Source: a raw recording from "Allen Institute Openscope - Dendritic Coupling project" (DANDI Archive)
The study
Awake head-fixed mice, free to run on a wheel, were habituated to Gabor-patch sequences and natural movies whose patterns were violated in later sessions. The project asks how coupling between apical dendrites and somata relates to how well visual input matches predictions.

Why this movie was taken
It is one excerpt of many recordings, not chosen for its content, and may be uneventful. Female mouse 621602 (Rbp4-Cre;Camk2a-tTA;Ai93, 167 days), anteromedial visual area. GCaMP6f in layer 5 pyramidal neurons brightens as calcium rises with activity. Two-photon planes recorded together at 11.2 Hz: left, nominal 0 um, aimed at apical dendrites; right, nominal 303 um, aimed at cell bodies. Bright cells can ghost at the same spot in the other panel. Clip 0 to 42.55 s, 160 frames (about 0.27 s each, 3 raw frames averaged); motion-corrected and denoised by the authors; fixed contrast set separately per panel, gamma 0.7; scale not recorded. Movies: 'Touch of Evil' reversed 0.8-9.8 s; 'worms' reversed 10.8-19.8; 'flower' forward then reversed 20.8-29.8; 'worms' reversed then forward 30.8-39.8; 'Touch of Evil' forward from 40.8; 1 s blanks between. Recorded running speed 0 throughout.

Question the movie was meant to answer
Does fluorescence change in either plane, when and where, and does any change relate between planes or to movie onsets, blanks or reversals?

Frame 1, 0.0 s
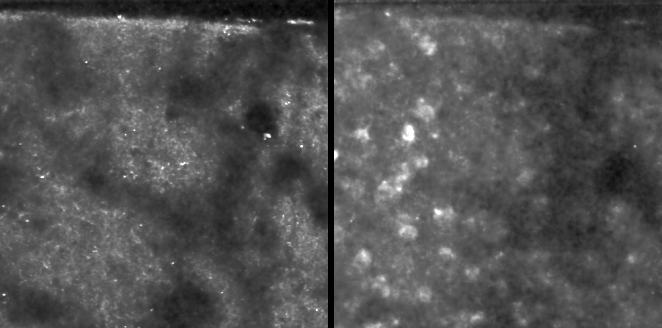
Layer 5 pyramidal neurons of the anteromedial visual area are sampled here at two levels of their vertical arbor: apical dendrites near the surface and cell bodies about 300 µm deeper. In cortex generally, the soma and basal dendrites receive much of the feedforward and local input, while apical tufts receive feedback from higher areas. Tuft calcium spikes can promote burst firing, and backpropagating spikes can carry somatic activity upward. Action potentials and dendritic spikes open calcium channels, and GCaMP6f brightens quickly, then fades over several hundred milliseconds. The experiment asks whether natural movies, their reversals and the blanks change activity in either compartment, and whether the two change together.

The mouse is stationary and the first movie has not begun. The superficial plane holds a dense mesh of fine processes with bright puncta, probably dendrites and spines cut in cross-section, interrupted by dark patches and bands that are probably blood vessels or their shadows. In the deep plane, scattered somata stand out from diffuse neuropil, several with dimmer centres consistent with GCaMP6f excluded from the nucleus. One compact soma is much brighter than its neighbours, but a single frame cannot separate recent firing from high indicator expression or chronically raised calcium.

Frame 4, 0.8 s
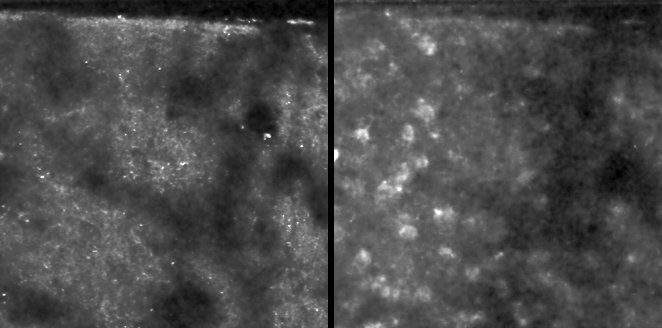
The brightest deep-plane neuron was caught at the end of a calcium transient. Its soma loses most of its excess brightness by 0.5 s and settles near its neighbours' level by 0.8 s, leaving a cytoplasmic ring around a dim nucleus. This answers the question left open at the start: high expression or chronically raised calcium cannot explain such a fast drop. The cell had probably just fired a burst, and pumps and exchangers were clearing calcium as GCaMP6f released it. Most nearby somata stay nearly steady, so the decay belongs to this cell rather than to a shift of the plane. A soma at the lower tissue edge has its own briefer transient, peaking at 0.3 s and gone by 0.8 s.

Diffuse background eases in both planes by about the same amount, so it is not a change confined to deep neuropil. The apical processes show no transient matching either cell. The large transient began before the clip and fell during the blank, so the first movie, only now starting, did not cause it.

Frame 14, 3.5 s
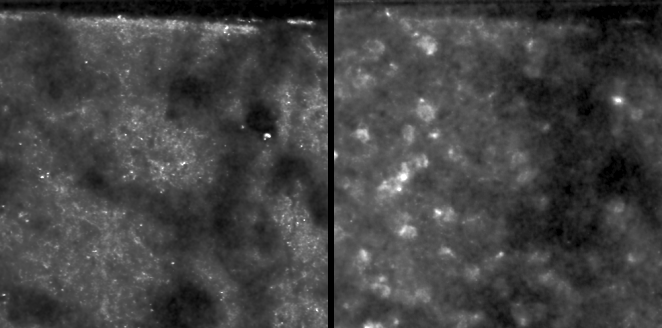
A small, scattered group of layer 5 neurons fires almost together, about two seconds into the first movie. One soma in the diagonal cluster is unremarkable at 2.1 s, brightens by 2.7 s, peaks near 2.9 s and has lost most of that signal by 3.5 s. This fast rise and slower fall suit a brief burst of spikes. A distant cell in the darker region rises alongside it but is still bright at 3.5 s, perhaps because it fired longer. A few small profiles, probably dendrites or edges of somata, also brighten around 2.9 s, while most somata stay steady, so focus drift is unlikely.

Shared input, perhaps a particular passage of the reversed movie, could recruit these cells; spontaneous co-firing is equally possible from one presentation. The delay argues against a simple onset response. The apical mesh shows no clear matching rise: these cells' tufts may lie outside the plane, or their somatic spikes may not have raised tuft calcium detectably.

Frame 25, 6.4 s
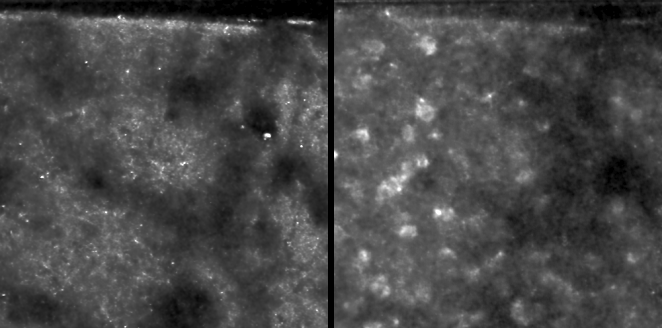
The paired firing ends and most of the sampled layer 5 population goes quiet, although the movie is still playing. The neuron in the darker region loses most of its brightness between 3.5 and 4.0 s and is near baseline by 4.5 s, so its longer glow was a brief transient rather than sustained firing. The active soma in the diagonal cluster has faded too. Both were clearing calcium as in the earlier decay. The distant cell does not fire again, but a soma low in the diagonal cluster has a short transient of its own, peaking at 6.2 s and already halved by 6.4 s.

From 5.6 to 6.4 s, a small branching process in the deep plane also brightens. Calcium may be entering a dendrite, through local synaptic input or spikes of its parent cell. Some somata change outline slightly, so a small focus shift cannot be excluded, but the rise is much larger here than in the tissue around it. The apical plane offers no secure evidence of coupled activity, and no movie transition occurs here.

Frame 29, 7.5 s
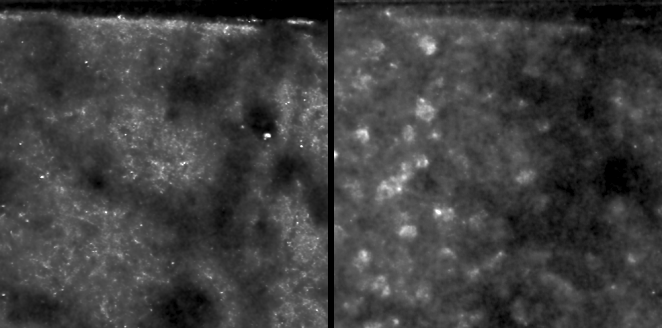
A slender deep-plane profile beside the dark region has a brief calcium transient while the movie continues. It begins to rise at 6.4 s, peaks near 7.0 s and is almost back by 7.2 s, a time course that suits a few spikes or a dendritic event. A short apical segment brightens weakly at 6.4–6.7 s and fades by 7.0 s. It does not lie over the deep profile, so ghosting is unlikely, but one weak coincidence cannot establish coupling.

The branching process stays bright until about 6.7 s, then fades to near its surroundings by 7.2 s. A rise and fall of about a second and a half suits a dendritic calcium transient.

Diffuse background falls from 6.4 to 7.5 s in both planes, by nearly the same amount, and as much in the dark, probably vascular patches as in bright tissue. Neuropil becoming quieter would spare vessel lumens more, so a uniform loss of added light, such as scattered or stray light, explains it better. Most bright somata hold steady. No onset, blank or reversal falls here.

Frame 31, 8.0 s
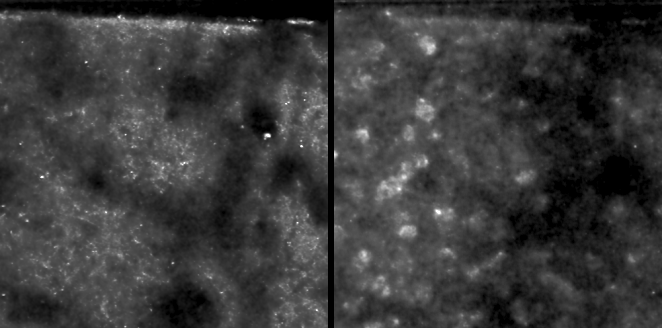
No sampled layer 5 neuron clearly starts a new transient, and the background light continues to fall at both depths. From 7.5 to 8.0 s the deep plane dims at each step, most visibly around the probable vessels, whose apparent widening is only dim tissue falling to the display floor. The apical plane loses almost as much, although this is harder to see against its brighter mesh.

Because vessel shadows and bright tissue lose similar amounts in both planes, the decline resembles a uniform background being withdrawn rather than dendrites and axons becoming less active. Blood absorbing light should dim bright tissue more than shadows, and a focus shift should alter outlines. Instead, the brighter somata and the apical processes largely keep their contrast. Scattered fluorescence or stray light is a possible source, but the frames cannot identify it.

The first movie is still playing, with its closing blank nearly two seconds away, so no stimulus transition coincides with the fall.

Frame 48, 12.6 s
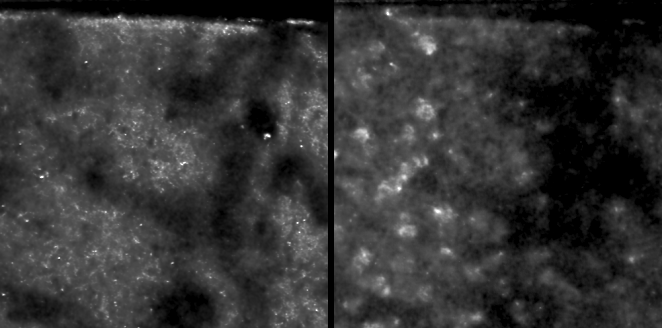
A few isolated deep-plane profiles have brief calcium transients, but the sampled layer 5 neurons do not respond together to the blank or to the second movie. The neuron by the dark region that fired in the first movie brightens again at 10.2 s, during the blank, and has mostly faded by 11.0 s. A crescent-shaped profile below the central cells rises from 11.0 s, peaks near 11.5 s and is back by 12.0 s, and another profile at the tissue's upper edge flares at about 12.0 s and is down by 12.6 s. These two follow the 10.8 s onset by about 0.7 and 1.2 s, which permits a visual response, but one trial cannot tie either to the stimulus.

Diffuse background reaches a low near 9 s, recovers gradually from 9.6 s through the blank to about 11.3 s, then drops again by 12.6 s. The apical plane follows the same course by nearly the same amount. This reversal and its spread through both depths further weaken the idea of quieting deep activity; uniform added light remains more likely. No apical dendrite pairs with the active deep profiles.

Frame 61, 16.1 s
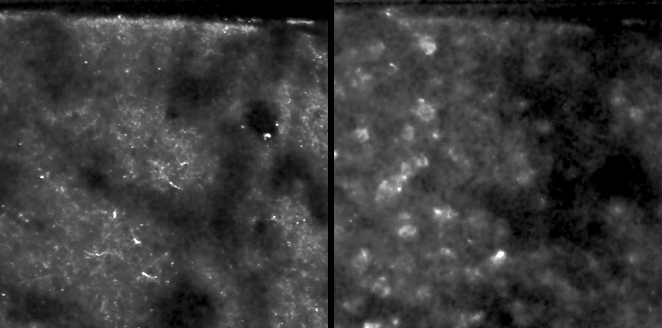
The apical plane now shows clear dendritic events, about 3.5 seconds into the second movie. Several separated branches brighten weakly at 14.2–14.7 s, dim by 15.0 s, flare together at 15.3–15.8 s and fade by 16.1 s. Synchrony across scattered segments suggests one neuron's tuft, or co-active tufts, driven by a widespread dendritic calcium event or a backpropagating burst.

A soma beside the dark region, the slender profile that brightened at 7.0 s, repeats this double time course. It lights at 14.5 s, dims by 15.0 s, and peaks again at 15.5–15.8 s. The apical segment that rose near 6.7 s is one of these branches, so this soma is a strong candidate parent. No connecting trunk is visible, and 0.27 s frames cannot order soma and tuft.

Other cells join only partly. One lower-edge soma fires at 13.9 s, another stays bright from 14.5 to 15.5 s, and two along the dark region fire only near 14.5 s.

Small deep spots at 15.5 s match branch positions and are probably ghosts; the candidate soma matches none of those branches. No onset or blank falls here; a movie passage or spontaneous activity could be responsible.

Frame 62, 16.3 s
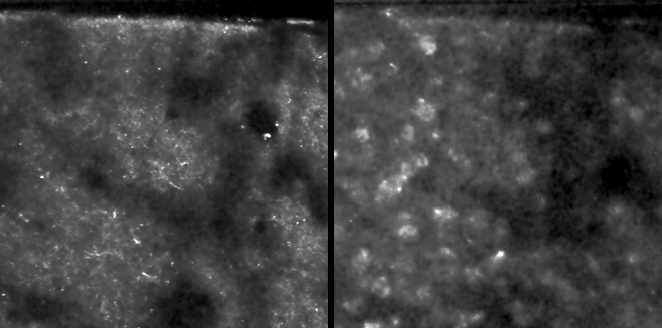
The apical event is ending: the flared branches dim further from 16.1 to 16.3 s, and no new segments join them. The deep-plane soma beside the dark region, which peaked with them, also loses brightness, leaving a smaller bright core. This parallel decline suits calcium clearance and GCaMP6f decay after a short burst. The matching fall continues the shared double-peaked course and keeps that soma a strong candidate parent, though without a visible trunk the link is not proven.

Meanwhile, diffuse background rises within one frame in both planes by similar amounts, and the deep vessel shadows shrink. Because a vessel lumen holds no indicator and both depths brighten alike, this is probably added light, scattered or stray, rather than neuropil firing confined to the deep plane. Nearby somata do not brighten together. No movie transition falls here.

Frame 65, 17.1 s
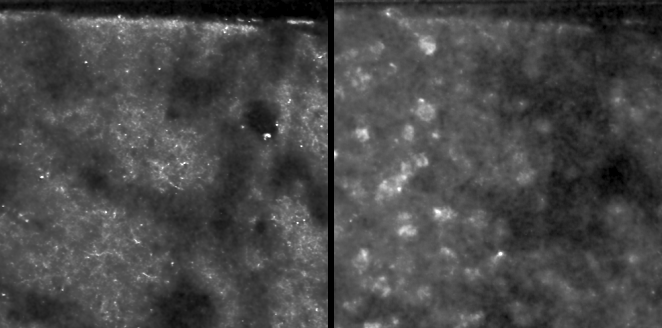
The apical event ends a little before its candidate parent soma finishes recovering. The flared branches lose most of their remaining brightness by 16.9 s and sink almost into the surrounding mesh by 17.1 s. The deep soma beside the dark region shrinks over the same steps to a small bright point that still stands above its earlier level. Decay over roughly a second and a half from the 15.5 s peak suits calcium clearance after a brief burst, and the soma's longer tail may reflect a larger calcium load there. Neither compartment shows renewed firing. The pairing remains suggestive, since no trunk joins them.

Diffuse background keeps rising in both planes, and most somata hold steady. The dark, probably vascular patches lift by nearly as much as bright tissue, so added light spread over both depths is more likely than neuropil firing. Reduced absorption by blood would not produce such an even rise. The second movie simply continues.

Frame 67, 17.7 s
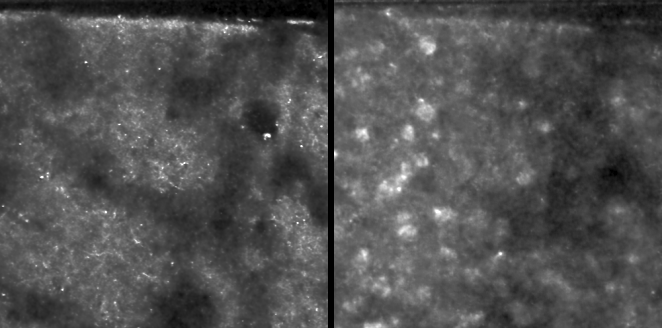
Background light rises further in both planes without a shared burst of layer 5 firing. Between 17.1 and 17.7 s the apical mesh and the deep tissue gain about the same amount, and the dim, probably vascular region lightens and narrows. So even a gain across vessels, somata and two depths argues for added scattered or stray light rather than extra calcium in deep dendrites and axons, or a focus shift of one plane.

Most established somata gain little beyond this, but the neuron that was recovering at the start of the clip brightens modestly by 17.7 s, perhaps firing again. Two small profiles at the edge of the dim region also stand out progressively over both steps. They may be somata or dendrites starting weak transients.

The compact point left from the candidate parent soma is smaller and dimmer by 17.7 s, which suits continued calcium clearance. The apical branches stay quiet, with no renewed paired event, and no movie transition falls here.

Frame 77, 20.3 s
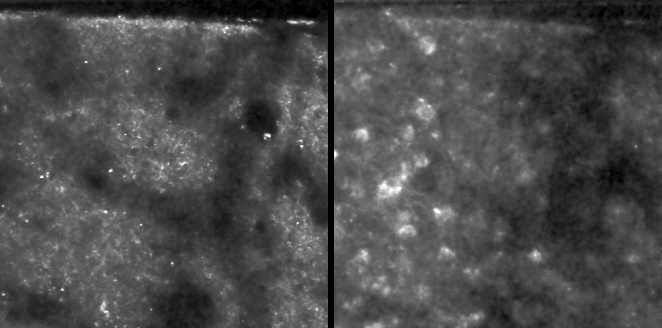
Several layer 5 neurons fire individually around the end of the second movie. A soma at the lower tissue edge flares by 19.5 s, dims by 19.8 s and is nearly back to its surroundings by 20.3 s, as expected of a short burst followed by calcium clearance. It rose before the blank, so movie offset did not trigger it.

At 20.3 s, half a second into the blank, the lowest soma in the diagonal cluster and a separate profile beside the dark region brighten, as does a small group of apical segments. None of these apical segments lies over a newly active deep cell, so ghosting is unlikely. They are also not the branches that flared at 15.5 s, and the candidate parent soma is silent. This timing allows an offset response, shared input or chance co-firing, and no trunk links the two levels.

Diffuse background falls again in both planes, so the widening dark region is not evidence of quieter deep neuropil. The compact point left from the candidate parent soma fades from view by about 19.5 s.

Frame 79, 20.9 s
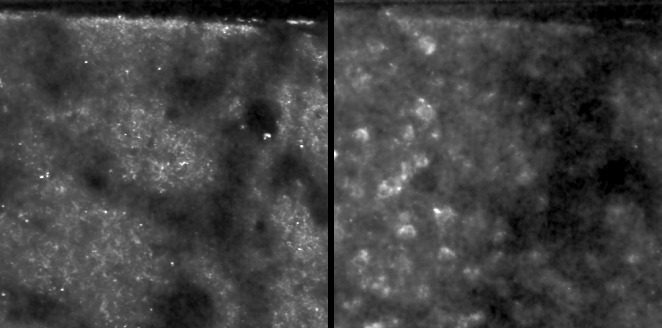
The layer 5 neurons that lit up during the blank are recovering, and the active apical segments fall quiet with them. The lowest soma in the diagonal cluster loses much of its signal by 20.6 s and returns to a ring around a dim nucleus by 20.9 s. The profile beside the dark region fades over the same steps, almost into its surroundings, and the small apical group sinks back into the mesh. Decay within about half a second suits calcium clearance after brief bursts, with no sustained firing through the blank. The similar time course keeps shared input or somato-dendritic coupling possible, but GCaMP6f decay would look alike in unrelated cells.

Diffuse background keeps falling in both planes and the probable vascular region darkens, while several established somata hold steady, so a loss of added light remains more likely than quieter neuropil. The 'flower' movie has only just begun at 20.8 s. The recovery started before it, and any onset response would barely have had time to appear.

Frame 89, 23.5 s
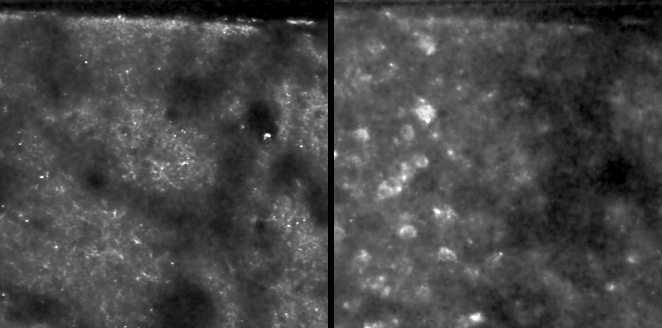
A few layer 5 neurons fire together about 2.7 s into the 'flower' movie, after an onset that recruited no clear response. From 21.4 to 23.0 s most sampled somata hold steady. Then, at 23.5 s, a large soma above the diagonal cluster brightens sharply across its cell body while another flares at the lower tissue edge. Both probably fired bursts within the last half second. A few small profiles nearby, probably dendrites, brighten as well, but most neighbouring somata change little, so focus alone is an unlikely cause. A shared movie passage or spontaneous co-firing remains possible.

Earlier, the short deep process that lit at 6.4 s brightens alone at 22.2 s and fades through 23.0 s. A second separate rise at the same place suits repeated dendritic calcium transients better than focus, though no parent soma is visible.

In the apical plane, two of the segments that flared at 15.5 s stand out slightly by 23.5 s. Their candidate parent soma has risen only slightly too, so this is at most the foot of a paired event. No blank or reversal falls here.

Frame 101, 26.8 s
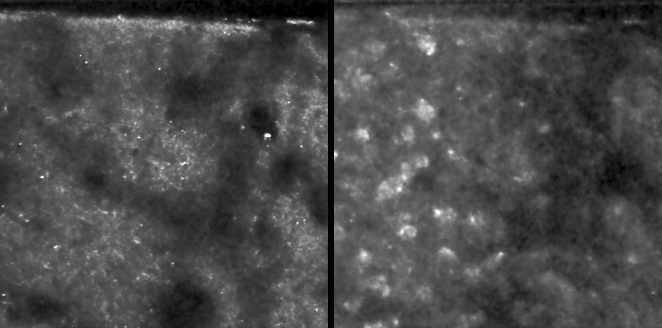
Layer 5 activity now reaches its strongest shared event so far in both compartments. By 23.8–24.1 s separated apical branches flare, including all of those that flared at 15.5 s, and the same candidate parent soma fires with them again. This repeat is the best evidence yet for one neuron's soma and tuft acting together. In mouse primary visual cortex, branches of one layer 5 tuft are strongly co-active and coupled to their soma (PMC6974354). Backpropagating bursts, tuft calcium spikes or both could be responsible.

At least five other somata brighten, including one above and one beside the diagonal cluster and another below it, so shared input remains possible. One bright apical segment absent at 15.5 s lies over a newly active soma, and another matches the soma beside the cluster; both may be ghosts. The recurring branches lie over no active soma.

The branches largely fade by 24.6 s. The soma beside the cluster recovers as fast, while the candidate parent and its neighbour decay until about 25.5 s, perhaps after longer bursts.

If the reversal falls midway, near 25.3 s, this event preceded it. Only two small deep profiles brighten afterwards, at 26.2 s, too few to establish a reversal response.

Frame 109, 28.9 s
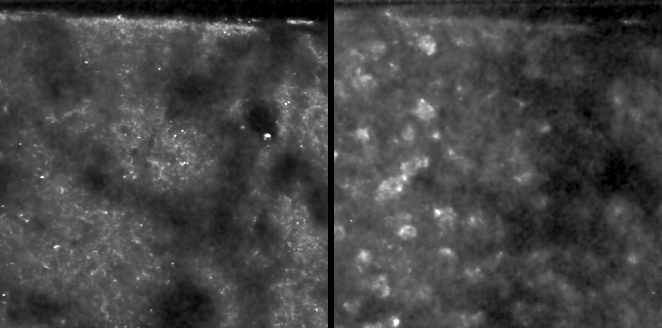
Layer 5 activity stays sparse during the flower movie's second half, with a few separate transients instead of another shared event. A compact apical profile, probably a dendrite or spine, brightens by 27.6 s, peaks near 27.8 s and then fades. A deep spot at the matching position rises and falls with it, so that pairing is probably a ghost, not evidence of somato-dendritic coupling. Beside the dark region, a weak deep profile emerges around 28.1 s, peaks at 28.4 s and fades by 28.9 s, which suits a brief calcium transient. A soma at the lower tissue edge begins to brighten by 28.6 s and is brighter at 28.9 s, probably from recent spiking.

The candidate parent soma below the cluster loses calcium signal gradually after 26.8 s, and its apical branches stay quiet. Most other somata hold steady. Background light falls slightly in both planes, so the deepening dark region does not show reduced deep activity. No movie transition falls here; the closing blank is still about a second away.

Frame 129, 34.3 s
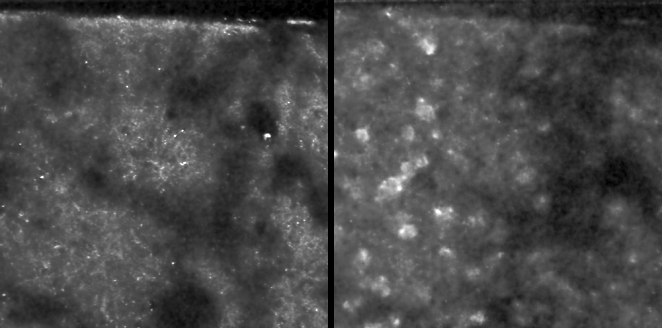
Layer 5 neurons take turns firing through the blank, and a small, staggered group follows the onset of the reversed 'worms' movie. The lower-edge soma brightens again to a peak at 29.7 s, so it probably kept spiking or fired again, then dims by 30.5 s. During the blank, a soma at the field's edge fires at 30.0 s and one toward the upper edge at 30.5–30.8 s. These precede the movie, so it did not cause them.

The middle soma of the diagonal cluster and a profile at the lower edge peak 0.5 s after the 30.8 s onset, and a soma by the dark region follows at 1 s. Such delays permit visual responses, but one presentation cannot show them. The lowest cluster soma rises from 31.8 s, stays bright until 32.9 s and is fading by 33.5 s, with part of a cell below lighting at 32.4 s. Close neighbours thus have separate transients, perhaps through different inputs, which argues against focus.

The compact apical profile that peaked at 27.8 s has a second transient at 31.8 s, as do a few other short segments until about 32.4 s. Its deep spot is again probably a ghost. The tuft seen at 24.1 s and its candidate parent stay quiet.

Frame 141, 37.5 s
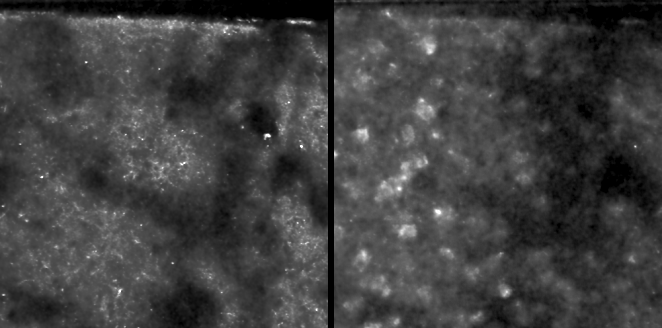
Layer 5 neurons keep firing singly or in small groups, with no population burst around the likely midpoint reversal near 35.3 s. The soma at the lower tissue edge flares at 34.8 s and is nearly recovered by 35.3 s, suiting a short burst. Two profiles near another part of that edge are bright by 35.3 s, stay so at 35.6–35.9 s and fade by 36.4 s. Their rise has already appeared around the presumed switch, leaving little time for visual processing and GCaMP6f to report a response.

At 37.5 s a compact soma below the central cells lights from near invisibility while its neighbours stay steady, so it probably just fired. A separate apical segment also brightens, perhaps a local dendritic event, but nothing links them and neither lies over the other. A new apical punctum has a matching deep spot, probably its ghost.

Diffuse background falls in both planes by 37.5 s as the dark region widens, so this is again a shared loss of light rather than quieting of deep neuropil.

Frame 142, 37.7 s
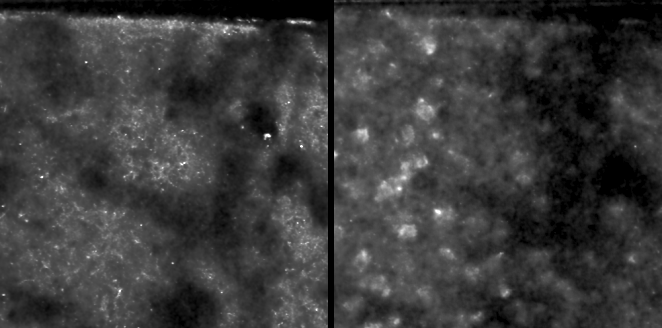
The compact soma that lit at 37.5 s is already recovering, so it probably fired only a short burst. Within one frame its bright core dims, leaving a weaker cell body with uneven signal, as calcium is cleared and GCaMP6f begins to release it. Part of this loss is shared with the surrounding tissue, but a small soma farther along the same side of the dark region holds nearly steady, so the extra drop probably belongs to the cell. The apical segment that brightened at the same time has only begun to fade.

Diffuse background falls further in both planes, by similar amounts, and the dark, probably vascular region spreads, while the established somata keep their outlines and no new cell lights. That continues the swing seen repeatedly in this clip, and added light common to both depths explains it better than quieter deep neuropil. The deep spot matching the apical punctum fades, as a ghost of a brief apical signal would. No movie transition falls here.

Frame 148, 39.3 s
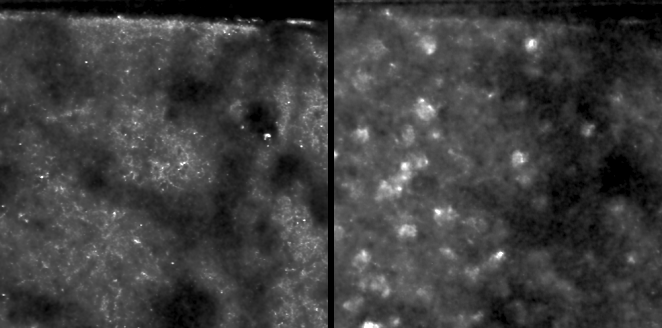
Layer 5 neurons fire in another shared event, the broadest at the cell-body level since 24.1 s, about half a second before the blank. A soma at the lower tissue edge and the candidate parent soma below the central cells brighten by 39.1 s. By 39.3 s three somata along or inside the dark region stand out sharply, and the middle of the diagonal cluster brightens too. Several immediate neighbours hold steady, so these are probably separate spike bursts with near-common timing rather than focus drift. The lower-edge soma, the candidate parent and two of the three somata by the dark region also fired near 14.5 s, so they may belong to a recurring co-active group. A movie passage or a spontaneous network event could recruit them; the blank has not begun.

The small deep process seen at 6.4 and 22.2 s rises again from 38.8 to 39.1 s and fades as the somata peak.

Apical involvement is slight but selective: two segments of the tuft that flared at 15.5 and 24.1 s rise with the candidate parent, while its other branches stay quiet. A weaker burst may have reached the tuft only in part, or calcium elsewhere may have stayed below detection.

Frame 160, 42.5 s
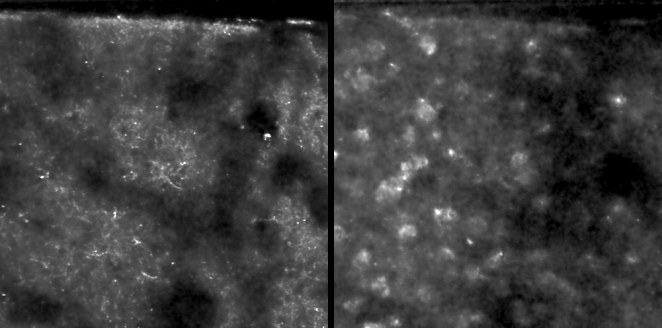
The shared burst ends around the start of the blank, and layer 5 neurons return to firing singly across the last movie onset. By 39.9 s the lower-edge soma and the two lower cells along the dark region have lost most of their signal, as expected of calcium clearance after short bursts. The candidate parent soma, brightest at 39.6 s, halves by then, and the two weak apical segments are quiet. A soma near the upper edge dims, brightens again at 40.4 s during the blank, then fades, so it probably fired twice.

A small profile inside the dark region lights at 40.7–40.9 s, at the 40.8 s onset and too soon to be a likely response. Another appears near 41.5 s, and a soma beyond it flares at 42.0 s and is recovering by 42.5 s. That last delay permits a visual response, but one cell on one trial cannot show it.

The curved apical segments of the recurring tuft emerge faintly from 40.4 s, a slow change that calcium or slight focus drift could produce. In the last frame two of them brighten abruptly and others slightly, probably the start of another tuft event that the clip cuts off. The candidate soma has not clearly risen, and a matching deep spot is probably a ghost.

